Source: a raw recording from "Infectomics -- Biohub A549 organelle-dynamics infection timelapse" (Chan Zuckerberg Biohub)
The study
Live A549 human lung adenocarcinoma cells carrying a fluorescent organelle reporter and a viral-infection sensor are filmed over time on Mantis, a correlative label-free and light-sheet microscope. The collection was made to follow organelles and cells with and without flavivirus infection. With this marker there are nine fields of Zika virus infection (MOI 5, well B1) and nine uninfected fields (well A1).

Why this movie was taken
It is one of the Zika fields, not chosen for what it shows. Top panel: fluorescence, green = SEC61B (endoplasmic reticulum), magenta = mCherry infection sensor. From general knowledge, not the record, such sensors are anchored in the ER and move into the nucleus once cut by the viral protease. Bottom panel: label-free phase of the same field, one plane. 55 frames, 30 min apart, 3 to 30 h after infection (archive's 'hours post perturbation' taken as the first frame); 0.186 µm per pixel. Fluorescence is a projection that may not span the full cell depth, at gamma 0.7 with fixed contrast; bright parts can saturate. Bleaching, drift and focus are uncorrected. Fields of one well can overlap.

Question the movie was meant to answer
Do the sensor signal, the ER marker and the cells' shape and number change over time after Zika virus is added, and if so when and in which cells?

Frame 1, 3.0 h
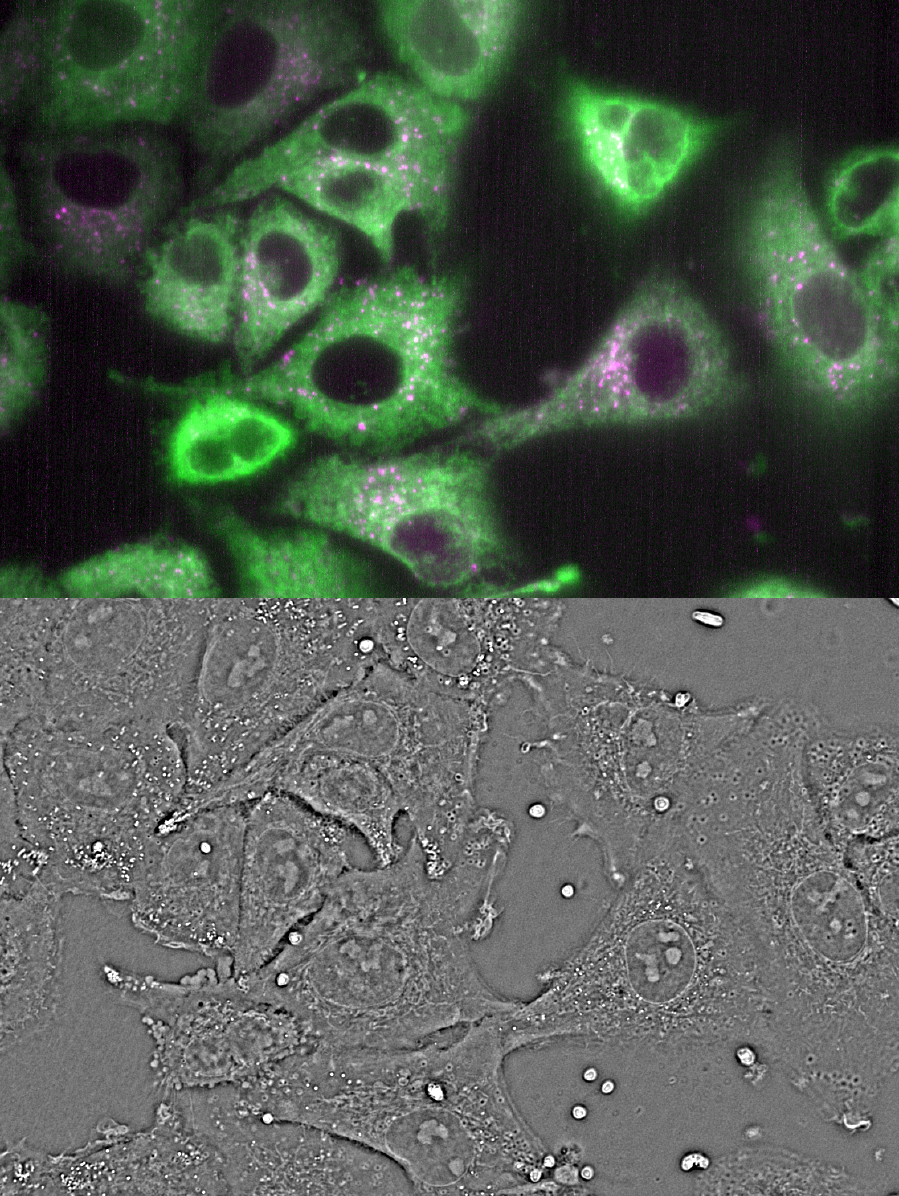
These A549 lung cells are about to be tested on how their endoplasmic reticulum (ER) copes when Zika virus takes it over. The ER normally spreads from the nuclear envelope through the cytoplasm, and SEC61B belongs to the channel that feeds newly made proteins into it. In flavivirus infections generally, the genome is translated at this membrane into one polyprotein. The viral protease NS2B-NS3 helps cut it up, and replication compartments form from ER membrane. If the sensor works as such sensors usually do, the same protease should release mCherry to the nucleus.

At 3 h most cells show no clear sign of that. SEC61B fills the cytoplasm and leaves the nuclei dark, and the cells are spread and attached, with smooth nuclear outlines and distinct nucleoli in phase. The sensor sits mainly in cytoplasmic puncta, often clustered beside the nucleus; these are possibly lysosomes or Golgi-related compartments holding reporter, rather than an even ER pool. A few nuclei, such as those of the elongated cell and the cell below centre, carry a faint sensor haze, probably baseline leakage this early, so a later rise matters more than its presence. Two compact cells have much brighter SEC61B surrounding several rounded dark compartments, perhaps lobed nuclei or vacuoles. Their state so early could reflect high reporter expression or prior stress as easily as infection.

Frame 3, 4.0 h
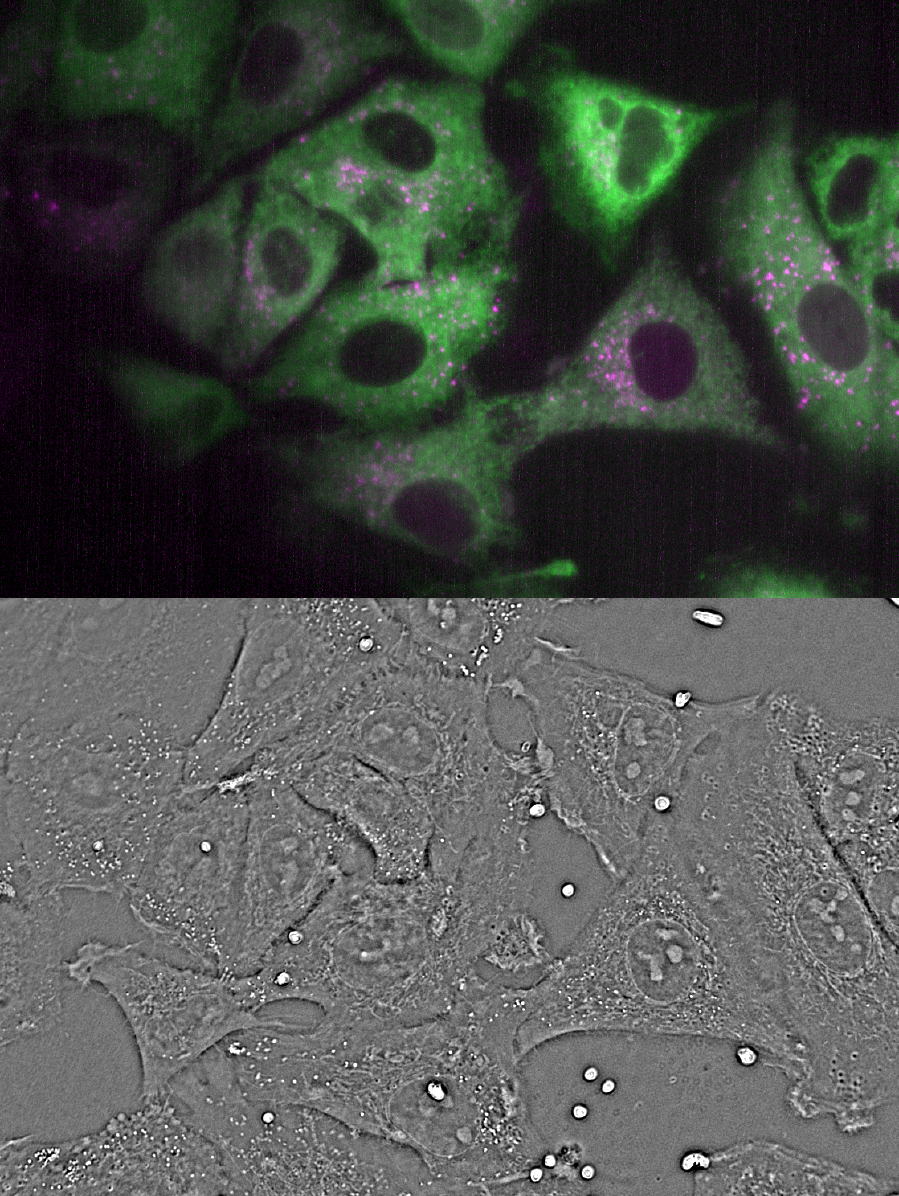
The cells are still spreading and moving, with no clear sign yet of viral protease activity: the sensor stays in cytoplasmic puncta, and the faint nuclear haze, as in the elongated cell, does not clearly rise. That fits an early stage in which any infected cell has probably made too little NS2B-NS3 to detect, though uninfected cells would look the same.

The compact SEC61B-bright cell at lower left flattens over the hour, pushing out a corner by 3.5 h and becoming a thin, angular cell in phase by 4 h. This argues against its being in terminal stress at 3 h. The elongated cell broadens into a triangle, and the central cell extends a protrusion at 3.5 h, then widens toward the gap, probably through actin-driven protrusion and new adhesions.

The abrupt SEC61B loss in the flattening cell is not evidence of ER loss, because its neighbours toward the left and lower edges dim together, suggesting uneven illumination or focus.

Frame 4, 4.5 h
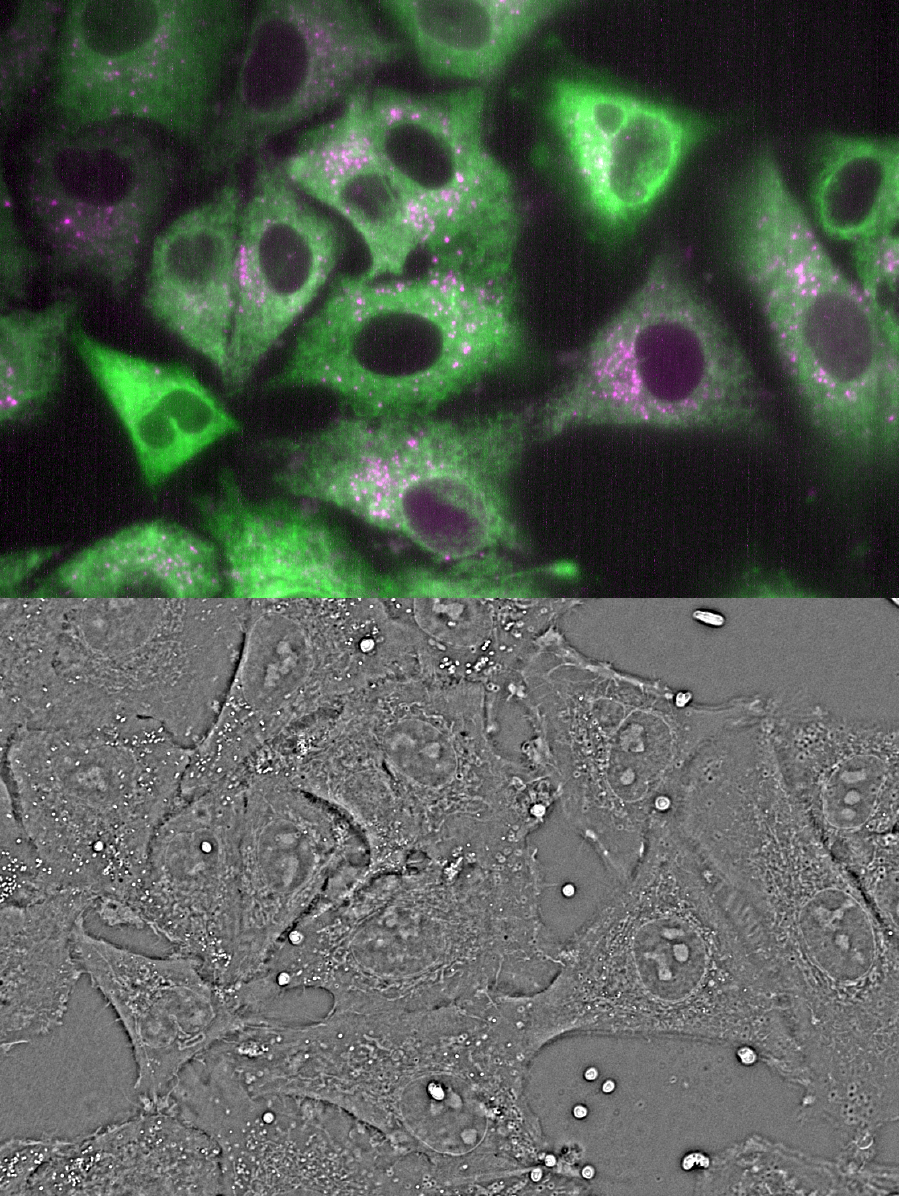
The cells keep their ER and go on moving, and the sensor still gives no clear sign of viral protease activity. mCherry stays in cytoplasmic puncta, and the haze in the nuclei of the triangular (formerly elongated) cell and the cell below centre is little changed. Uninfected cells and cells with too little NS2B-NS3 to detect remain indistinguishable.

SEC61B returns within 30 min in the angular lower-left cell and its neighbours together. This supports an optical cause for the earlier dimming, since so large an ER pool is unlikely to be rebuilt in step across cells. In the angular cell, SEC61B now outlines two joined dark lobes with ER running into the cleft between them, which favours a deeply folded nucleus over vacuoles. That shape is probably unrelated to infection, as this cell already had rounded compartments at 3 h.

In phase, the central cell's ruffled margin smooths into a thin edge beside the gap, probably as actin ruffles settle into a flat lamella.

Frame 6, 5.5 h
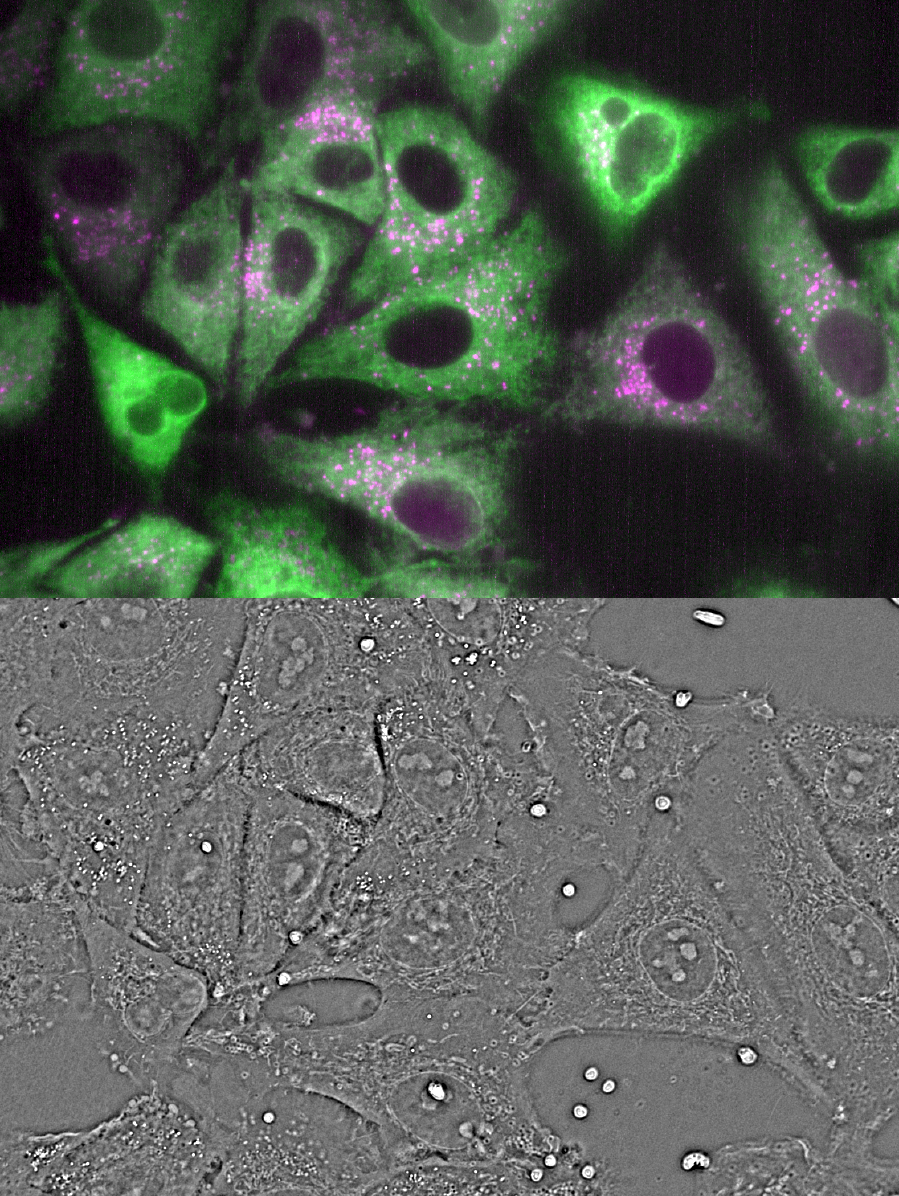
The cells are rearranging their contacts while the sensor still gives no clear sign of viral protease activity. Above centre, a small cell that overlapped its right-hand neighbour and reached down to the central cell pulls that protrusion back, mostly between 5.0 and 5.5 h, and becomes a compact polygon. Its neighbour's SEC61B-filled cytoplasm extends down beside it, and sharp boundaries appear in phase, probably because actomyosin contraction and new protrusion turn overlap into side-by-side contact.

The angular lower-left cell withdraws its right corner and rounds that edge. Its two dark lobes now look more separate, with ER between them, so a folded nucleus remains plausible but two nuclei are also possible.

In the cell below centre, the nuclear mCherry looks more even as the ER signal overlying the nucleus thins. That could unmask existing haze, so it is not yet evidence of sensor release; most other nuclei stay dark and puncta persist.

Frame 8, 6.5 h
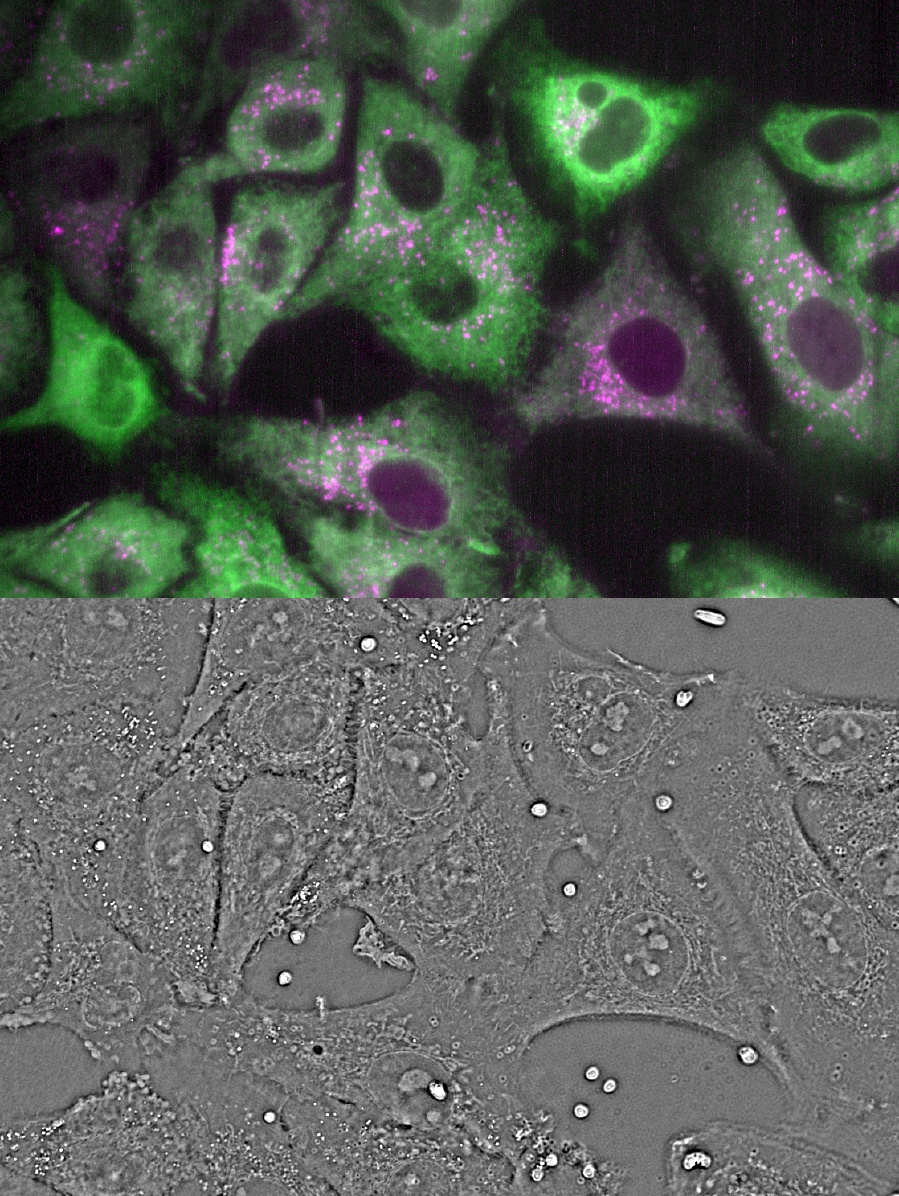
The central cell is retracting its trailing side, still without clear evidence of viral protease activity. Its long left arm pulls in mostly between 5.5 and 6.0 h, widening the slit beside it into a broad cell-free gap. By 6.5 h the cell body is more compact, and a small ruffle stands on the gap margin in phase. Probably rear adhesions let go and actomyosin pulled the arm in, then actin began protruding again. SEC61B fills the shortened cell, so its ER was carried along.

SEC61B now veils the nuclei of the central cell and several neighbours. Because this happens in several cells together, a focus shift is likelier than nuclear shrinkage.

The angular lower-left cell broadens again, and its lobes come to look like one indented outline, favouring a folded nucleus over two nuclei.

The nuclear mCherry below centre is even but not clearly stronger. Another hazy nucleus at the lower edge has moved into view, so it does not show new sensor release.

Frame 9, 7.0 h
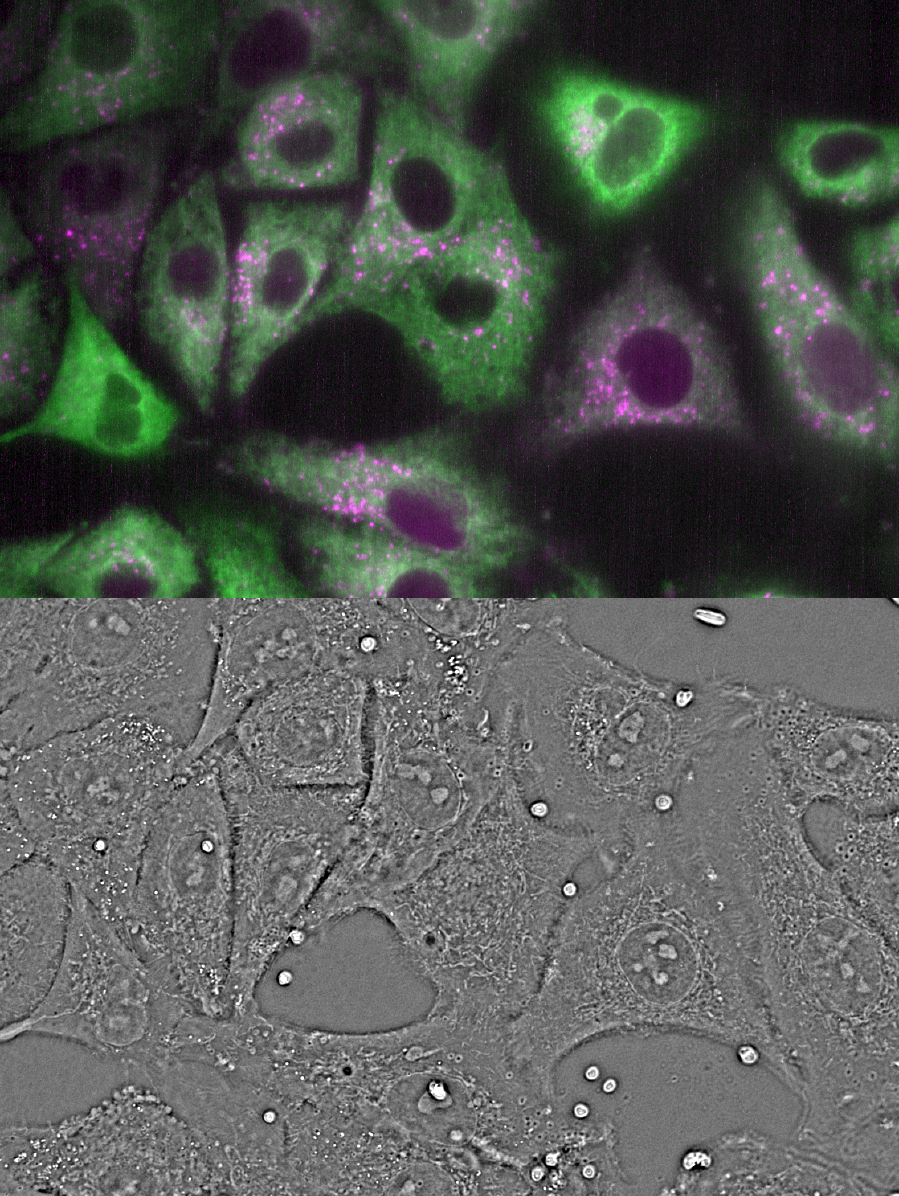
The cells are tightening and sharpening their contacts, and the sensor still gives no firm evidence of viral protease activity. mCherry haze becomes discernible in the nuclei of the paired narrow cells left of the gap, but the SEC61B veil lifts from their nuclei and several others at the same time, while fine ER detail in thin margins fades. Refocusing to a different depth would explain this, so existing haze may simply be unmasked. The central cell's nucleus stays dark, so the haze differs between cells, but only a continued rise would suggest sensor release.

The left cell of the pair draws in its broad upper end and becomes spindle-shaped, and the cleft between its partner and the compact cell above, open since about 6.0 h, straightens, probably as actomyosin tension draws their borders taut. The central cell's ruffle on the gap margin gives way to a smooth edge, so that protrusion has not closed the gap.

In the angular lower-left cell, SEC61B again outlines two lobes that appear joined at a waist, still compatible with a folded nucleus.

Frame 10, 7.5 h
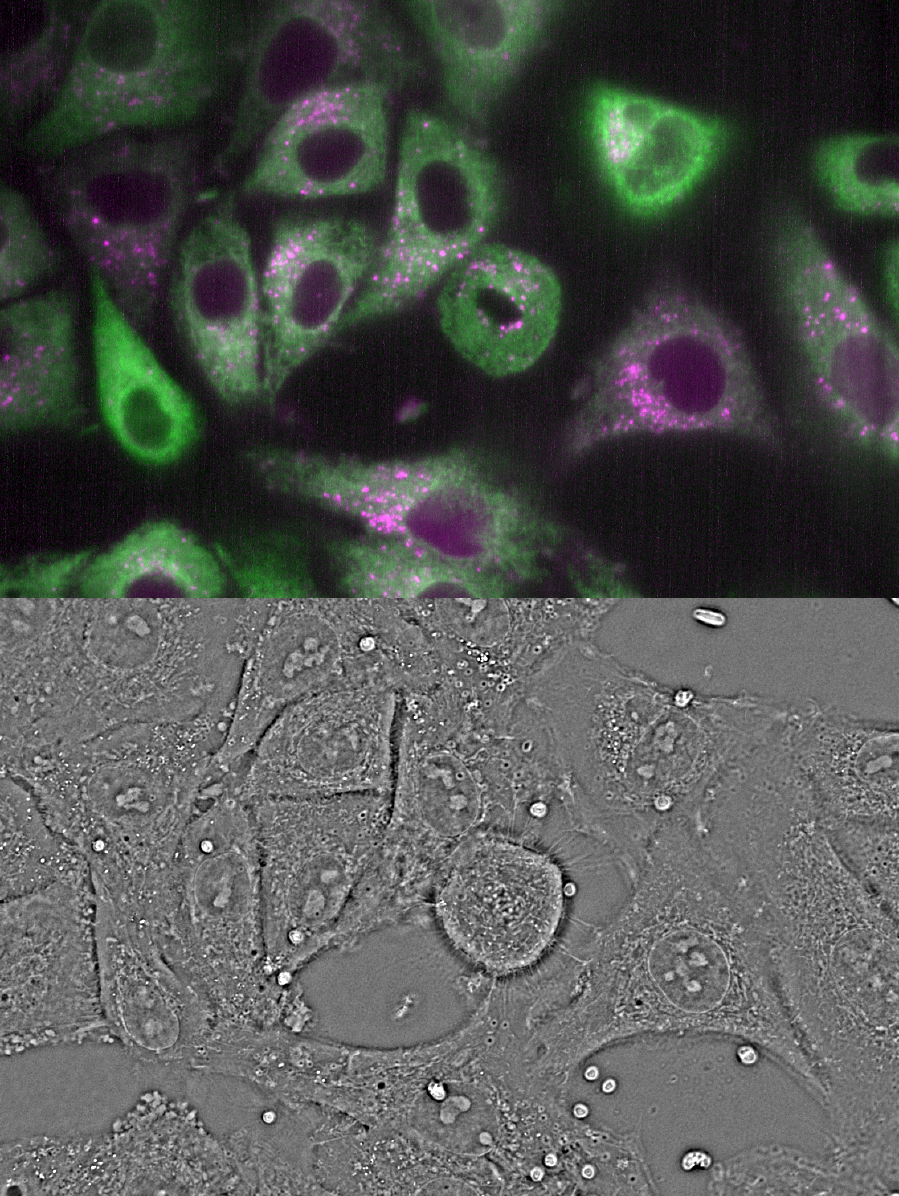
The central cell has probably entered mitosis. Between 7.0 and 7.5 h it goes from spread to nearly spherical, with fine retraction fibres radiating to its old footprint in phase and fresh bare space around it. Cortical actomyosin and rising internal pressure typically drive such rounding. SEC61B now fills a ring around a narrow, ragged dark slit, probably condensed chromosomes near a plate with ER excluded, and no nucleolus or nuclear rim is visible. Its nucleus was already irregular and indistinct in phase at 7.0 h, so the earlier arm retraction may have been an early step. The smooth, unblebbed outline and retained ER argue against death; division would settle it. With the nuclear envelope open, nuclear sensor release cannot be read in this cell.

The angular lower-left cell narrows to a teardrop, and its lobes resolve into one oval nucleus with nucleoli, favouring a folded nucleus over two. Elsewhere mCherry puncta persist and nuclear haze is not clearly stronger, so protease activity remains unproven.

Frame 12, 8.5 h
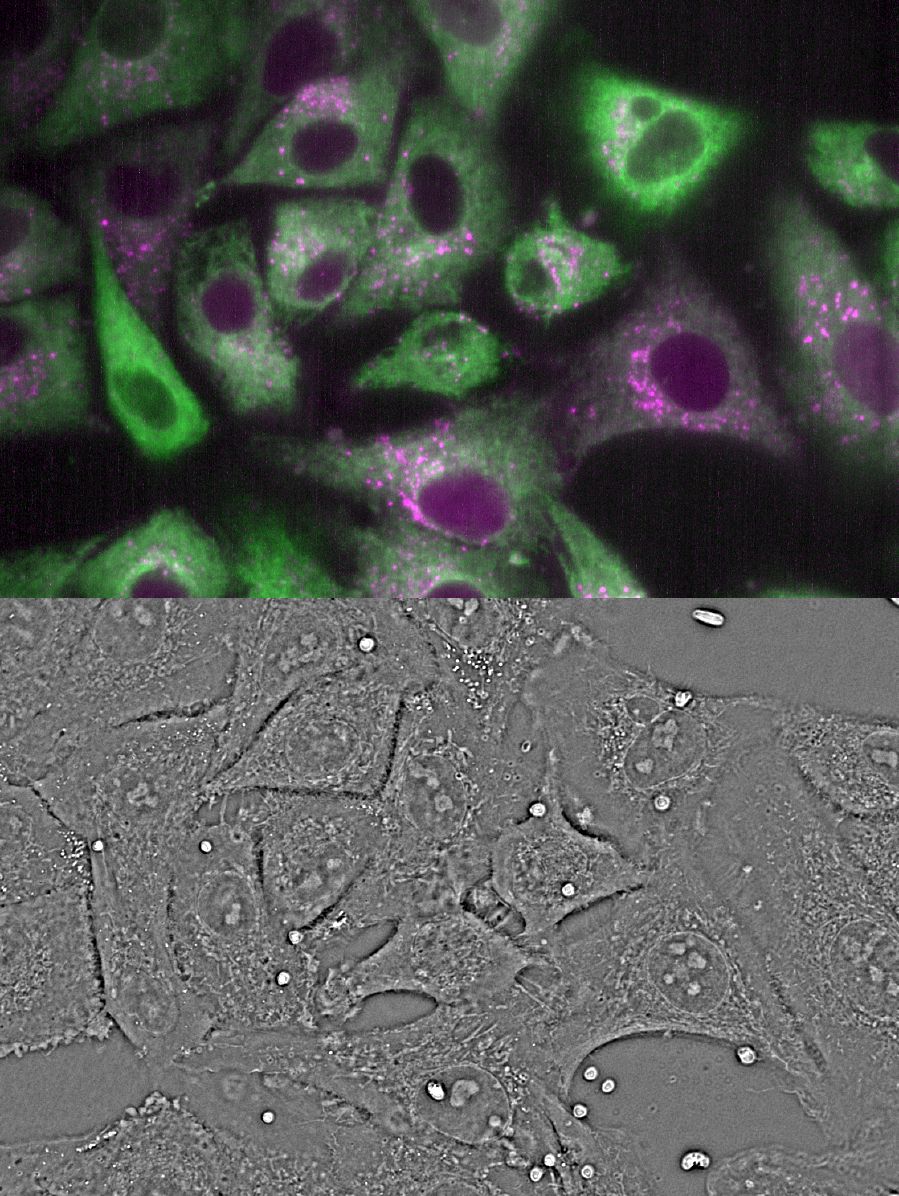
The central cell has divided, confirming the mitosis inferred at 7.5 h. By 8.0 h it has become two daughters on either side of the former dark slit, as expected if that slit was the metaphase plate. Both inherit SEC61B-filled ER and mCherry puncta. By 8.5 h they have re-spread into angular shapes, the lower one covering much of the old gap, probably as cortical tension falls and adhesions re-form. Irregular dark areas within the ER are probably re-forming nuclei, with no obvious mCherry filling. Ridged phase material between the daughters could be a midbody remnant or retraction fibres. Whatever its infection state, this cell could still complete division.

Of the paired narrow cells, the left one broadens its lower end while its partner withdraws its tail.

Below centre, the mCherry-hazy nucleus looks rounder and somewhat brighter as the ER veil clears from it. Sensor release is possible, but nuclear turning or refocusing could do the same; a sustained rise is needed.

